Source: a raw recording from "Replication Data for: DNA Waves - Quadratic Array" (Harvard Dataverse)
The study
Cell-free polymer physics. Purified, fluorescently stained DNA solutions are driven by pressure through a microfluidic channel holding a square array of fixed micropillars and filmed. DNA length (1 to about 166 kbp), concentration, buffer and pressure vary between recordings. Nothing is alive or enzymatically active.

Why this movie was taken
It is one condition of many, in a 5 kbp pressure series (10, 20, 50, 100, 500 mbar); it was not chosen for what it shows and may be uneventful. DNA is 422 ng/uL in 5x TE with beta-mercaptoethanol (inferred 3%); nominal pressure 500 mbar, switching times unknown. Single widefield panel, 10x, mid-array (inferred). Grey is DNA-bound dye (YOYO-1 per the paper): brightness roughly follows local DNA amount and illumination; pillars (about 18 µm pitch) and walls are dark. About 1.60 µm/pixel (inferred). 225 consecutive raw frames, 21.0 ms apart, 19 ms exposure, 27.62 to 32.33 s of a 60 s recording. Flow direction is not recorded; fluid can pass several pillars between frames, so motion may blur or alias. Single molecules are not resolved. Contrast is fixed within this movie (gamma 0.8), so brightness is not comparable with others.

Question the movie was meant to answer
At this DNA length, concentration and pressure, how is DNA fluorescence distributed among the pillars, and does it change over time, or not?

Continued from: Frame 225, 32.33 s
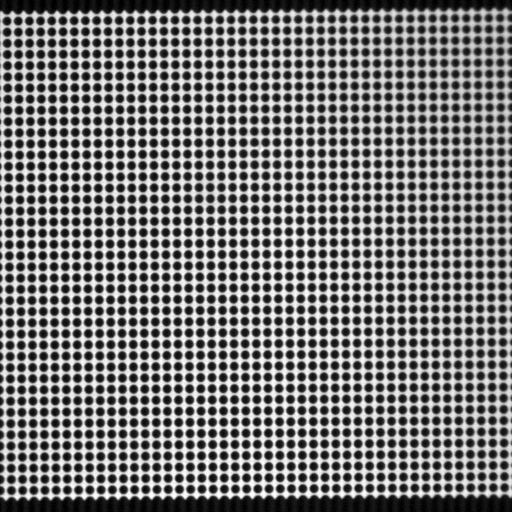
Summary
The system is a cell-free solution of modestly overlapping 5 kbp DNA coils, far smaller than the gaps between pillars. Pressure drives it through the array, where shear and extension should stretch the coils while thermal motion recoils them, probably within milliseconds to tens of milliseconds. In longer, concentrated DNA, stored elastic stress can organise molecules into waves.

No wave or band appears from 27.62 to 32.33 s. Across many pillars, YOYO-1 fluorescence is even and steady to about 0.1% overall. Within each repeat it is uneven: the sheltered gaps between successive pillars are about 10% brighter than the lane throats throughout. The same solution at 10 to 100 mbar shows the opposite, so DNA may be collecting in those gaps, although dye alignment, pillar deformation or optics could contribute.

The liquid is flowing. From about 31.24 to 31.49 s a faint disturbance runs down one lane away from the dimmer end at about 6 mm/s, brighter ahead and dimmer behind. From 31.57 to 31.68 s a compact particle runs down another lane in the same direction at about 8 mm/s.

The likely explanation for the lack of waves is that short, weakly overlapping coils share too little elastic stress.

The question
DNA is evenly distributed from pillar to pillar and does not change lastingly, but it is not even within a repeat: the steady sheltered-gap excess is present from 27.62 to 32.33 s. The only changes are two brief, lane-confined streaks, one at 31.24 to 31.49 s and one at 31.57 to 31.68 s.

The movie answers clearly for lasting, many-pillar patterns and for flow in the two lanes marked by streaks. It cannot say whether the gap contrast is DNA amount or orientation, exclude gap-sized patterns smeared within an exposure, or speak for times outside these 4.7 s. One recording cannot separate the roles of length, concentration and pressure. Related work reports no waves for DNA shorter than the row spacing (PMC10893274), which fits a roughly 2 µm contour and an 18 µm pitch.

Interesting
1. The gap contrast reverses with nominal pressure: sheltered gaps are about 4% dimmer than throats at 10 mbar, 10% dimmer at 50 and 100 mbar, and 10% brighter here. DNA-depleted dead zones at pillars are known for longer DNA (PMC10603618); at high speed short DNA may instead collect in recirculating zones. Confidence is high for the contrast, low for its cause. Polarised confocal imaging, with a small DNA-free dye as a control for pillar shape, would test this.

2. The 6 mm/s disturbance carries extra signal for some 0.4 mm ahead of it and a deficit behind it, and it is slower than the later 8 mm/s particle. It may be a bulky clump shedding DNA into faster liquid. Confidence is high for the motion, low for the identity. High-speed imaging with a second DNA dye would show what travels at the boundary.

3. Bright particles move in the same direction at about 0.2 mm/s in the 20 mbar recording and 1.3 mm/s at 100 mbar, so speed rises roughly in proportion to pressure up to the 6 to 8 mm/s seen here. Confidence is moderate, because each speed rests on one or two particles. Tracer beads at each pressure would give the flow curve and show any elastic resistance.

